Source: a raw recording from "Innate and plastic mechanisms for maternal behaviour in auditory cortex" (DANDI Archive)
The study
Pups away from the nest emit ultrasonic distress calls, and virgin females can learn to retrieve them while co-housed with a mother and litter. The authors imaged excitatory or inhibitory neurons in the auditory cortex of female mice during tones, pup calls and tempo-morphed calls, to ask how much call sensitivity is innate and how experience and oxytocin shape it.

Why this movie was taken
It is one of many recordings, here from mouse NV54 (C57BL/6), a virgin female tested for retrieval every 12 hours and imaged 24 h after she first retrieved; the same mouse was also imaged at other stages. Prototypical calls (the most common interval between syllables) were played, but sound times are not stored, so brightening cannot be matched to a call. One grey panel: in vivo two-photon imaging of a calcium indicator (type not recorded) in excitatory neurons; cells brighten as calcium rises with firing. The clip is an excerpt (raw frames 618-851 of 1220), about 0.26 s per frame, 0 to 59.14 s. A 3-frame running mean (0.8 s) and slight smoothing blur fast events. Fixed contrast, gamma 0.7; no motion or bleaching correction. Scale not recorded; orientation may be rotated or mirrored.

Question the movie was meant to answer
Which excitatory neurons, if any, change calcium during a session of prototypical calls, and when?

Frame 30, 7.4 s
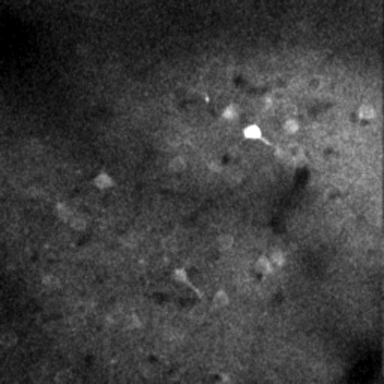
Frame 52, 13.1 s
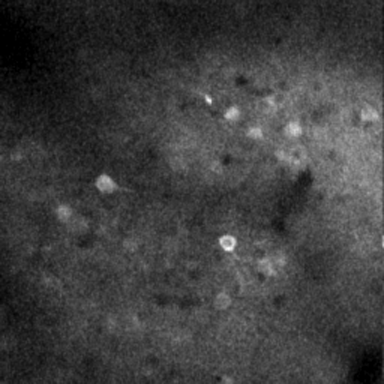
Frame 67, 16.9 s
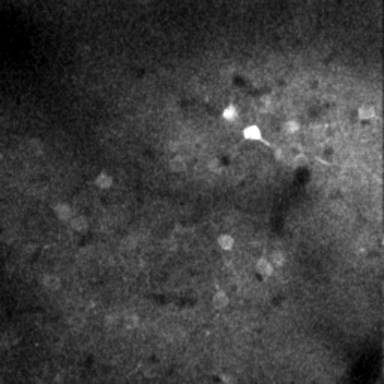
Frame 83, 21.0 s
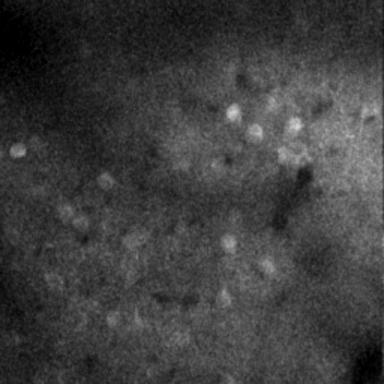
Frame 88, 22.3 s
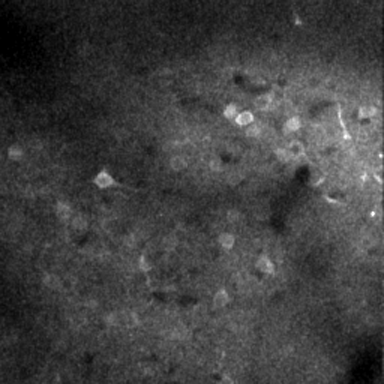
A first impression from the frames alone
A distant neuron joins most, but not all, of the strongest responder's bursts. Seen: the small neuron lights its soma and long dendrite near 6, 37 and 57.6 s, rises modestly at 27 s and faintly at 47 s, and stays dark at the strong 16 s burst. It has no clear burst of its own at other times in the frames shown. Its response is more transient than the leader's. Inference: a shared input that sometimes fails to reach threshold in the second cell, or a multi-step connection from one to the other, would give this asymmetric pairing. The skip at 16 s argues against optical leakage from the leader.

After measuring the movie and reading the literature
Two distant cells share a 10-second beat
In one minute from one mouse, a small auditory-cortex neuron lit up with five of the brightest neuron's six bursts, but those bursts come every 10.3 seconds, so both cells are probably answering the same repeated pup call rather than each other.

The test that would settle the cause cannot be run: sound times are not stored. What follows is one pair of cells, six bursts, one mouse.

The sighting is right. After registration and local background subtraction, the small neuron responds on five of the brightest neuron's six bursts and fails at 16 s, where its step is -22 units. The faint 47 s event is about twice the largest step away from bursts, and nothing clear occurs elsewhere. Distance, shape and steady neighbours rule out leakage and movement.

What the stills hid is the beat. The six bursts start 39-41 frames apart, every 10.3 s, and all five events of the small cell fall within about one frame of it. A scan that picks sites and events automatically finds this period in the main movie at three of six qualifying sites, which are the two cells and the bright one's dendrite. None of 12 other traced cells is significantly locked, though one is weakly positive on all six cycles. In the same mouse at baseline another structure fires on six of six cycles of the same length; at six days the bright cell's three large bursts fit that grid.

A common, machine-timed stimulus, presumably the pup-call playback named in the record, is the best explanation, at about 85%. Against it, the scan finds no such period in four of six movies, although few sites there had enough events to test.

Once both cells follow one clock, coincidence says nothing about wiring. A connection is further weakened by the failure at 16 s, by an order that cannot be resolved, and by six days, when the small cell's site stays at noise during three large bursts. A different focal depth could explain that silence. Per-trial sizes correlate at 0.53, but six trials and a clipped bright cell make that uninformative.

The failure may follow call identity. The session name lists three calls; if they rotate, trials two and five share one call and are the weakest. Chance gives that one time in five, and the order is unknown.

Running means and clipping could blur onsets and flatten the bright cell, but could not make the beat. The excerpt limits the count to six.

Nearest in print that I opened is PMC8354639, which separates stimulus-locked from shared trial-to-trial correlation in mouse auditory cortex. Only this particular pair is left as new. The source paper could not be opened. This is an ordinary pair with a likely common cause, not evidence of coupling.

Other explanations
1. Call-identity tuning explains the skip (about 30%, as a part of the above). The raw session name lists three calls. If they rotate in fixed order, trials 2 and 5 are the same call and are S's two weakest (-22, 311). Chance 3/15 = 0.2. Call order is unknown, so untested.
2. Connection from L to S (about 5%). For: S never fires clearly without L (0 such events) and per-trial S and L steps correlate at r=0.53, n=6, with L clipped. Against: the shared clock already predicts the coincidence; S failed at 16 s; order unresolved; S's site stays at noise in L's 3 large bursts at 6 days. A focal-plane change could hide S there. No stimulation test is possible.
3. Internal 10 s rhythm, animal movement or scanner noise with that cycle (about 8%). Not excluded without sound times; the baseline recurrence in 1 of 3 qualifying sites as a perfect 6 of 6 clock favours a machine-timed source.
4. Leakage (under 1%): 160 px apart, own soma and dendrite shape, no signal at the 16 s burst.
5. Motion or focus (about 1%): neighbours stay steady when S lights; shifts at most 4.4 px.
6. Chance between free-running cells (under 1%): 5 of 5 S events are on the grid.

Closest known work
Nearest: PMC8354639 (opened, passages). Mouse auditory cortex two-photon imaging; separates signal correlation (responses time-locked to a repeated stimulus) from noise correlation (shared trial-to-trial variability). Same: two cells co-active because of one repeated stimulus. Differs: tones and noise, a methods paper, many trials. Left as new: only this pair, with pup calls, in this mouse.
PMC2214813 (opened, passages): awake rat auditory cortex; sparse, often brief responses, nearly silent cells near responsive ones. Differs: electrodes, no pair, no pup calls.
PMC9347310 (opened, passages): mouse auditory cortex excitatory cells over 5 days; 66 of 543 complex-sound responses changed across successive days. Same: responses may differ between days. Differs: no maternal experience, no pairs.
PMC11538960 (opened, passages): pairwise correlation against distance and vocalization responses in young mice. Differs: age, adult calls.
PMC8387235 (opened, passages): virgin auditory cortex responses to pup calls rise in co-housing. Differs: no cell pairs.
PMC5830453 (abstract only): responses to vocalizations vary widely between neighbouring cells.

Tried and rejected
Leakage, motion and chance. The S dendrite trace was dropped as an independent readout. The neuron at (147,274) at 6 days was first taken for S, then rejected: 33 px off with another dendrite. I had said other cells do not share the phase; K weakly might (6 of 6 positive, p=0.098), so this is narrowed to 'not significantly'. I had counted the clock in 2 of 3 opened movies; the blind scan gives 2 of 6, with 6 days supported only by L's 3 large bursts. The second periodic site at baseline, (189,116), has clear events on 4 of 6 cycles and an unselected period p of 0.138, so it is weak.
Data processing: the 3-frame running mean and smoothing widen events and prevent ordering, and display clipping flattens L, but none of them could create a 40-frame period or a separate soma and dendrite. The excerpt (raw frames 618-851) gives only six cycles; coupling over all 1220 frames was not testable. Frame 1 finds L already decaying, as a burst before the clip would leave it, but that burst is unseen.

